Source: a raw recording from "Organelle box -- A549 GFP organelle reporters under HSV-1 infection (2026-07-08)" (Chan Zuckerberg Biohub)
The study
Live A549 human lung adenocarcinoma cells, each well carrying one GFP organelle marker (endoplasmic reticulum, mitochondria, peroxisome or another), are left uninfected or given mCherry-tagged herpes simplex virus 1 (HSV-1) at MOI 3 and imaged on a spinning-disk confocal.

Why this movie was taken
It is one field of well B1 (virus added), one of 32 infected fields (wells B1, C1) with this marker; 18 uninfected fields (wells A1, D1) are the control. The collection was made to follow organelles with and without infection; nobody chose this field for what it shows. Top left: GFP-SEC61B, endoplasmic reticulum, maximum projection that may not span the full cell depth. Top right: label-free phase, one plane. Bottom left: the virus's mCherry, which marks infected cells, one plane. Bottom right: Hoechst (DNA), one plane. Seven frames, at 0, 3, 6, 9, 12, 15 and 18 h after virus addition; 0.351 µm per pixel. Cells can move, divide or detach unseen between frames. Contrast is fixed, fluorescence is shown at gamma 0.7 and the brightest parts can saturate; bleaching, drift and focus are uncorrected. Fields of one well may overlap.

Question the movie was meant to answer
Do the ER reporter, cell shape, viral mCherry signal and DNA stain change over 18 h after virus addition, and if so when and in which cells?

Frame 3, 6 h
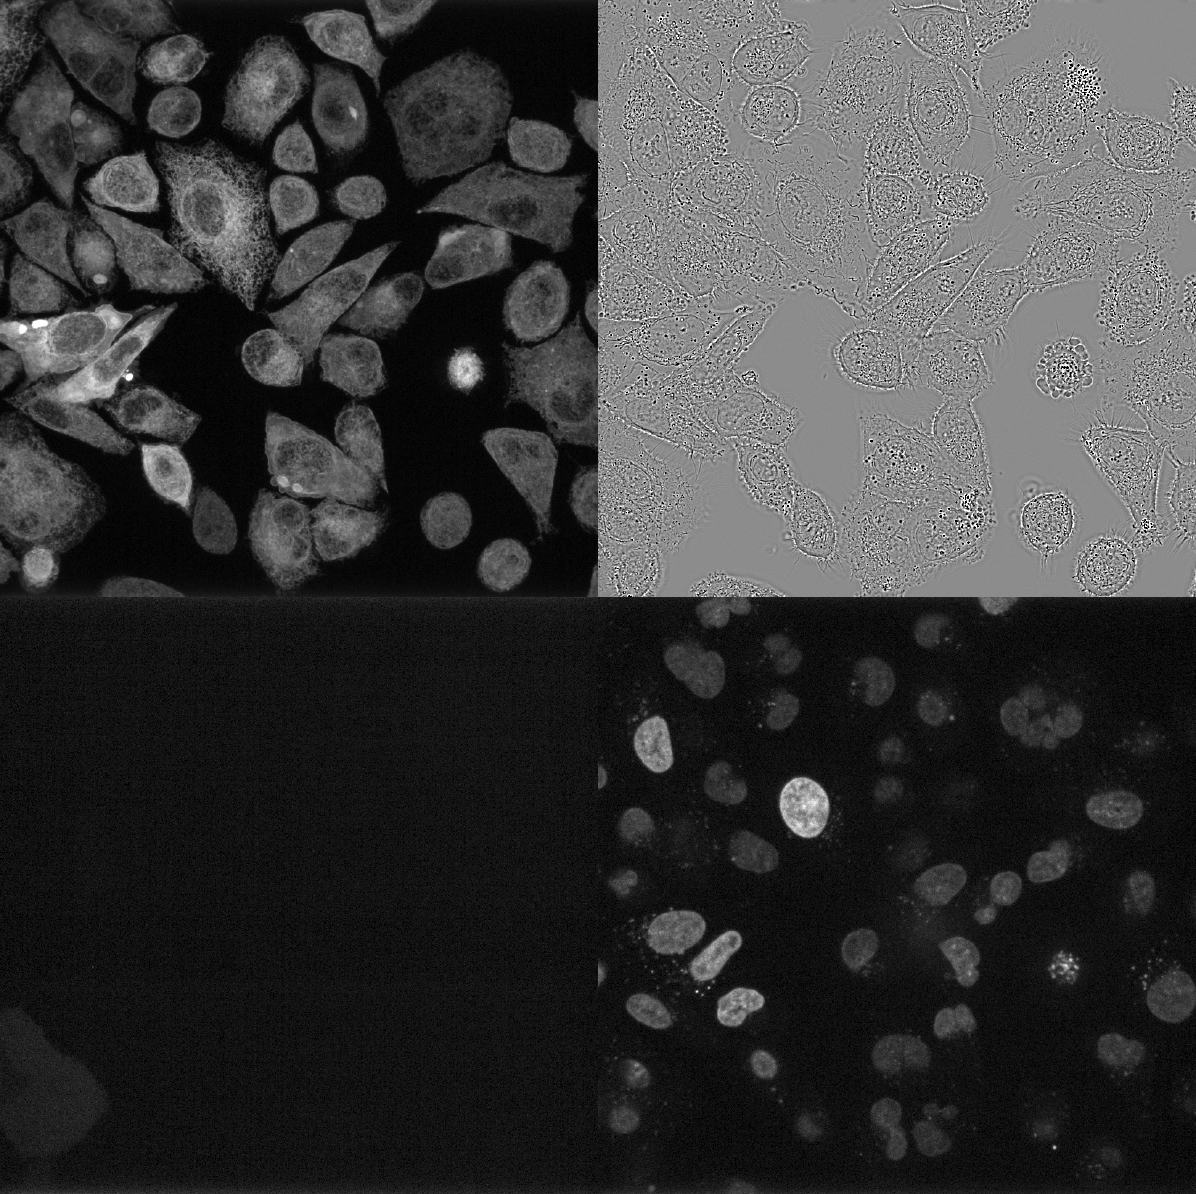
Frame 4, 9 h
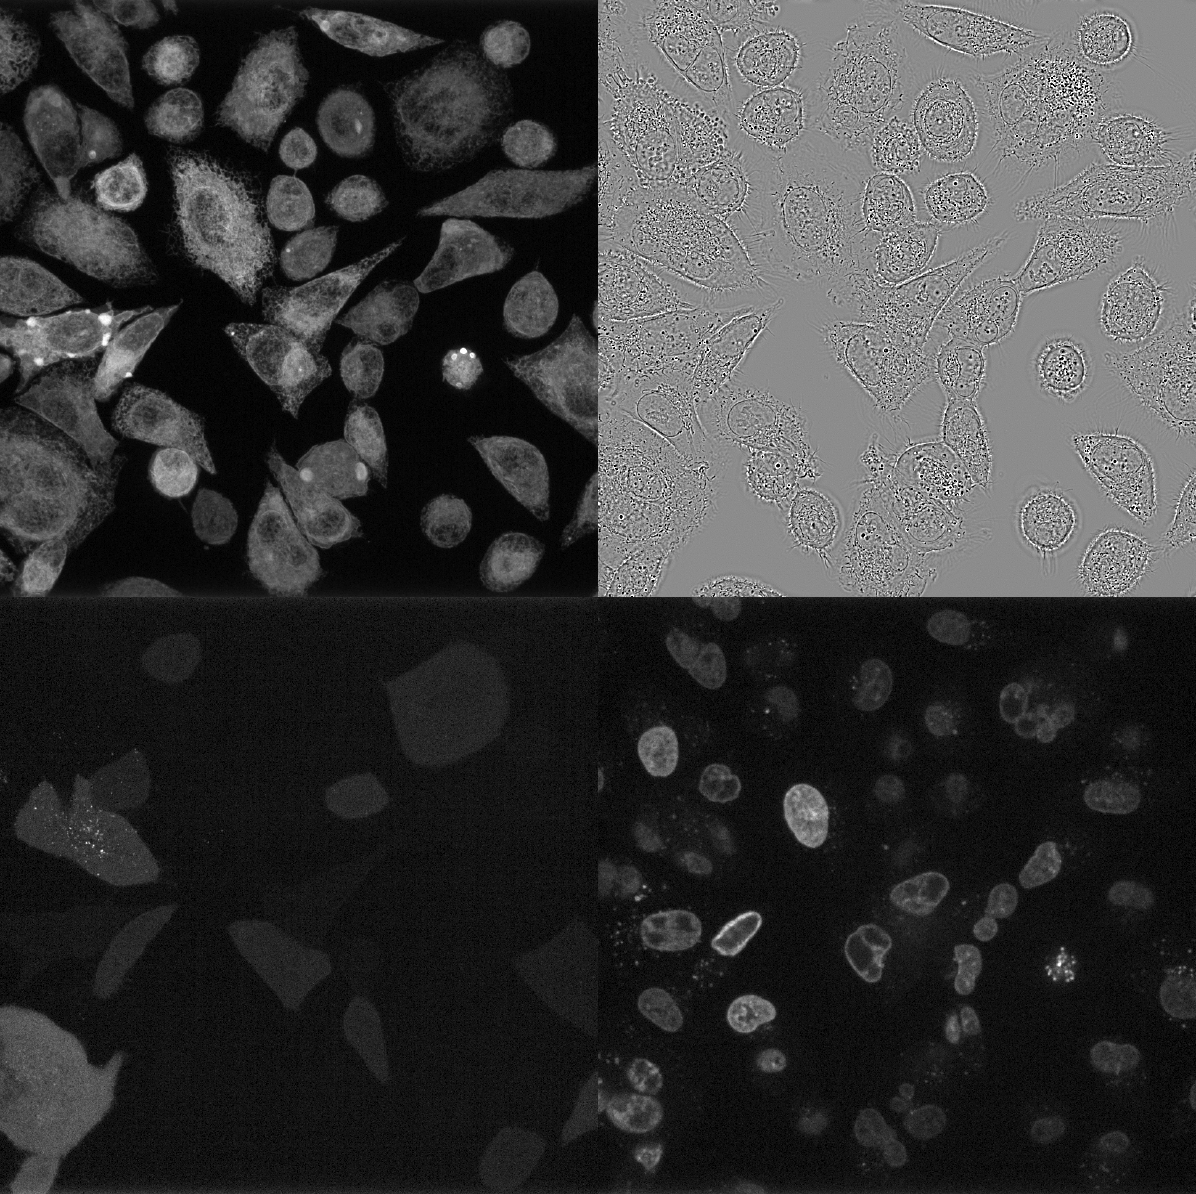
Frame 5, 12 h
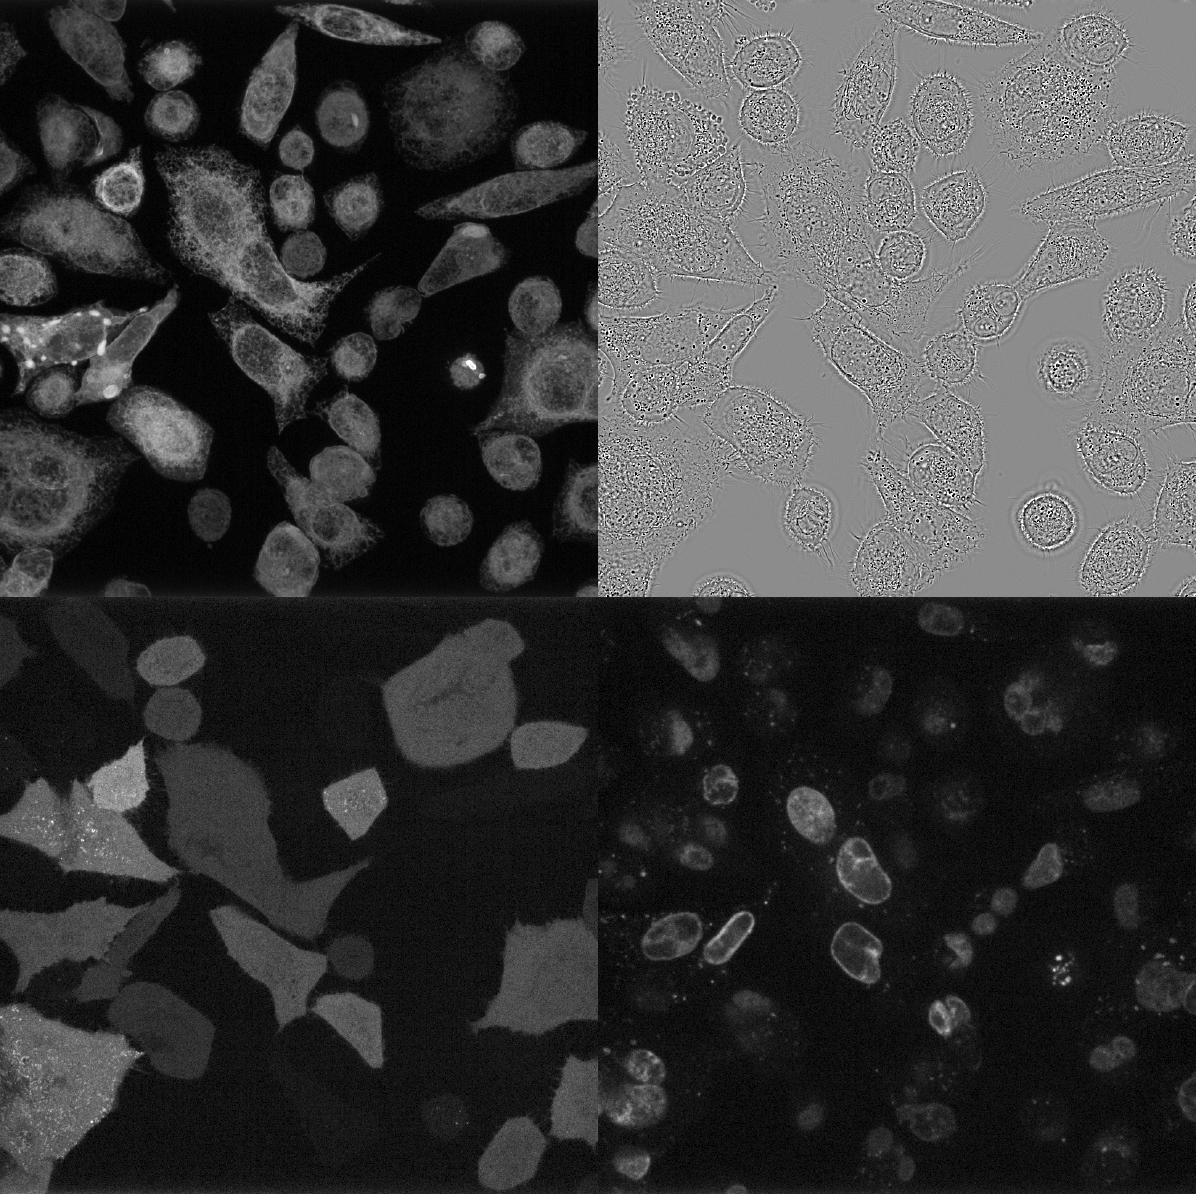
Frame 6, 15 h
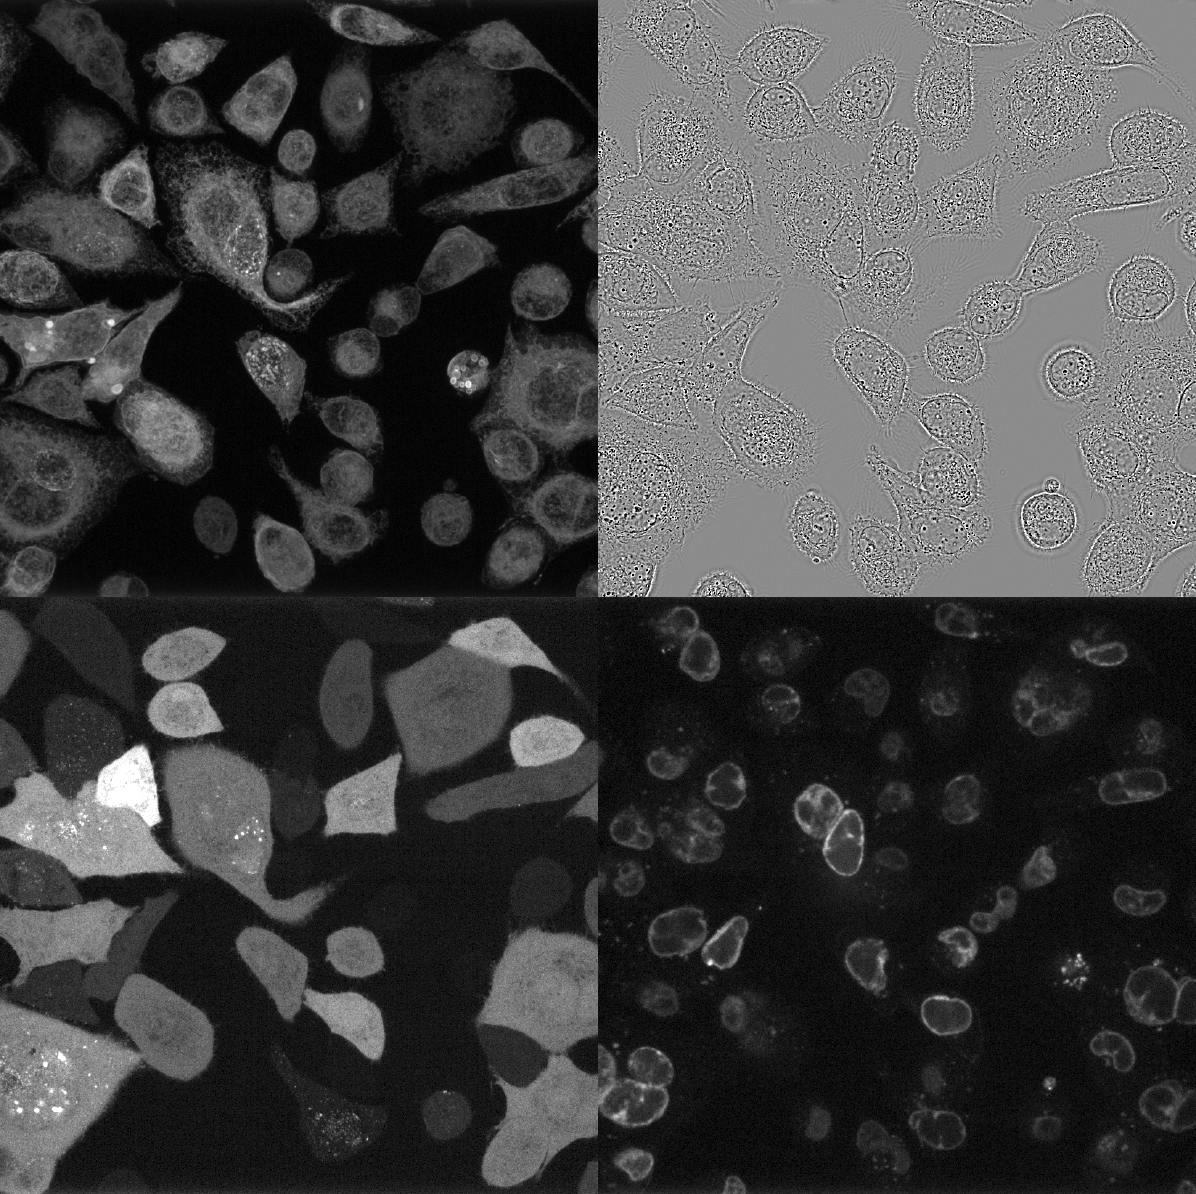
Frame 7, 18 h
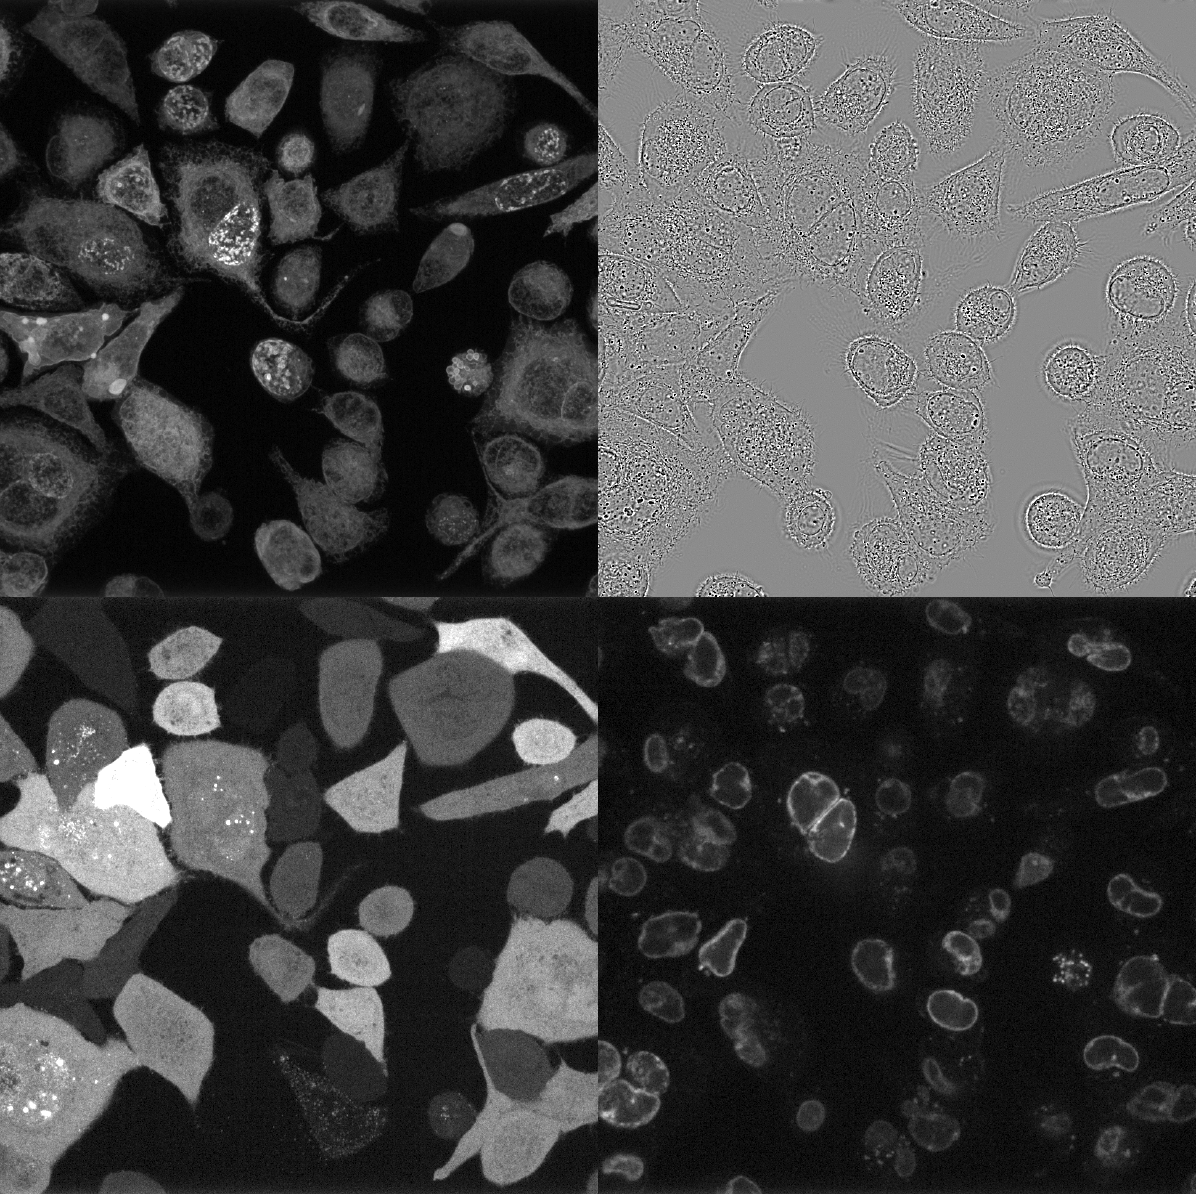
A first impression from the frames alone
Two nuclei in an apparently shared cytoplasm run the same late-infection sequence several hours apart. Seen: the neighbour's DNA is rimmed at 9 h, coarse mCherry foci lie over it at 15 h, and SEC61B granules stud it from 15 h and strongly at 18 h. The central nucleus is still textured at 12 h and rimmed only at 15 h. It seems to gain a few mCherry foci at 18 h and has almost no SEC61B granules. The mCherry around both is equal from 12 h. Known: HSV-1 replication compartments form from genomes inside each nucleus, and capsids leave across that nucleus's own envelope. Inference: remodelling is paced by a local nuclear clock, such as genome load or replication start, rather than by the shared pool of viral protein. The order DNA rim, then foci, then nuclear membrane granules may be a usable staging series. If fusion let viral products or genomes reach the second nucleus, the lag would measure how fast a late cytoplasm drives a nucleus.

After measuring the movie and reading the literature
Nuclei sharing one infected cell change hours apart
In four of four herpes-infected cells that appeared to merge and then grew membrane granules, the bright granules sat mainly on one nucleus although all the nuclei shared the same viral red protein for at least six hours.

HSV-1 copies its DNA inside nuclei, and its capsids leave through each nucleus's own envelope. A fused cell with several nuclei therefore asks whether late infection is set by the cytoplasm or by each nucleus. No membrane, lamin, capsid or replication label and no z-stack exists here, so cause and mechanism are untested.

In the main movie two cells are separate at 9 h, the central one at mCherry background and its neighbour just above it. At 12 h they share one outline with flat mCherry, best explained by fusion. The neighbour's DNA is partly rimmed at 9 h, the central nucleus's only at 15 h. At 18 h SEC61B granules cover about 34% of the neighbour and 2% of the central nucleus. No control detection reaches the granule threshold (0/494).

A search by eye of four infected movies found four cells with a visible history of separate bodies and bright granules. In all four the granules lie mainly on one nucleus. Two are strong: this pair, and a B_1_4 pair in which a dim and a bright GFP cell became one of intermediate GFP (index 2.29 against 0.92 at 18 h, mCherry nearly equal). The B_1_4 trio is weak (1.06 against 0.48 and 0.52), and the main triple is insecure, since its left nucleus scores high on a dim baseline. All four are in well B1; none was seen in the two C-well movies. A possible synchronous granular cell, cut by the edge of C_1_13, was not counted.

Some results weaken a local clock. In the trio the recipients had mCherry foci within 3 h, and granules did not differ clearly at 15 h. A DNA-rim lead is readable in only two of four cells. In three the granular nucleus came from the cell with dimmer SEC61B, so origin and stage are confounded. The proposed series fails for foci, which most granular nuclei lack.

The lagging nucleus may have carried its own late infection, which MOI 3 makes plausible; then fusion only fails to erase old asynchrony. A truncated GFP projection could hide granules on one nucleus, and one-plane Hoechst can mimic a rim lag. In the main pair both nuclei are in the Hoechst plane, which makes this unlikely there but not excluded.

No paper comes with the record. The nearest opened work stages HSV-1 between cells, not between nuclei of one cell; asynchronous nuclei in a shared cytoplasm are known in malaria (abstracts). Ten searches found no per-nucleus staging in fused herpes-infected cells; closed or older literature could hold it. Frequent z-stacks with capsid, lamin and ICP8 labels would decide.

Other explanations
1. Fused, but C was already infected late by its own virus: about 50%, a version of the best explanation. For: MOI 3; 123/131 nuclei mCherry-positive by 18 h. Then fusion merely fails to erase old asynchrony.
2. A nuclear difference unrelated to time (cell of origin, cell cycle, genome load): about 30%. For: only 35/131 nuclei are granular at 18 h; in (a), (b) and (c) the granular nucleus came from the cell with dimmer SEC61B, so origin is confounded with stage. Against: the same nucleus also led in DNA rim in 2 of 4.
3. Projection or focus artefact: about 10%. For: GFP is a maximum projection that may be truncated; Hoechst is one plane, and in (b) the lagging nucleus is out of focus at 9 h, so its rim lag is unusable. Against: in (a) both nuclei are in the Hoechst plane and both are ER shadows in the projection, and granules stop at the border.
4. Two cells that merely touch: about 7%. Against: no internal border and flat mCherry, while unfused touching cells keep different levels.
5. Saturation or segmentation: under 3%. Under 1% of pixels saturate, and ellipse shifts keep (a), (b) and (c) apart at 18 h.

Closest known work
Nearest opened: PMC7948757 (passages). Dual-reporter HSV-1 stages single live cells and finds strong cell-to-cell variation at MOI 3. Same: staging and asynchrony. Left as new: asynchrony between nuclei inside one fused cell, read by SEC61B granules.
PMC5962101 (passages): nuclei scored inside HSV-1 syncytia; only salubrinal-treated infected Vero cells formed them. No stage per nucleus.
PMC13556964 (passages): review of syncytial HSV-1; nothing on nuclear asynchrony in passages read.
PMC6546242 (passages): proteins can spread between replication compartments within one nucleus, not between nuclei.
PMC6107581 (passages): CHMP4B puncta at the nuclear rim in HSV-1, not associated with the ER protein calnexin; this argues against equating them with SEC61B granules.
PMC6406291 (passages): VAPB rises at the nuclear envelope; no SEC61B in passages read.
PMC10470535, PMC13408688 (abstract openings only): asynchronous nuclei in a shared cytoplasm in malaria parasites. The general idea is known.

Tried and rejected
Fixed order rim-foci-granules: not supported for foci. At 18 h 4/35 granular nuclei have foci and 16/35 pass the rim score. The strong B_1_4 pair shows granules without foci.
Main triple (three bodies at 6 h, one outline at 9 h): lower nucleus 1.72 [1.52-1.88], upper 0.65 [0.47-1.73] (overlap), left 1.56 [0.73-1.58] on a dim baseline (absolute 300, 78, 131); the normalised score goes against one-nucleus confinement for the left nucleus.
Main lower-left cell: asymmetric at 12-15 h (5.2/0.6%, 4.7/0.4%) but equal at 18 h (3.2/3.4%); partly off-frame, not counted.
C_1_13 left-edge cell: granules over both nuclear lobes at 18 h. Its two lobes or nuclei already abut at 6 h and it is cut by the edge; a possible synchronous case, not counted as fused.
Multinucleate cells without bright granules (C_1_9, C_1_13, main right) are uninformative; some indices there vary from 0.3 to 1.5 on dim baselines.
Main elongated granular cell: a single folded nucleus, not a counterexample.
The second rim score was unstable (B_1_4 incoming 2.58 at 12 h, 1.03 at 15 h; lower recipient 1.04 at 12 h although partly rimmed by eye) and is not used. Two of four a check blanks lay on cells; a check blanks are used. The hunt for fused cells was by eye and not blind.

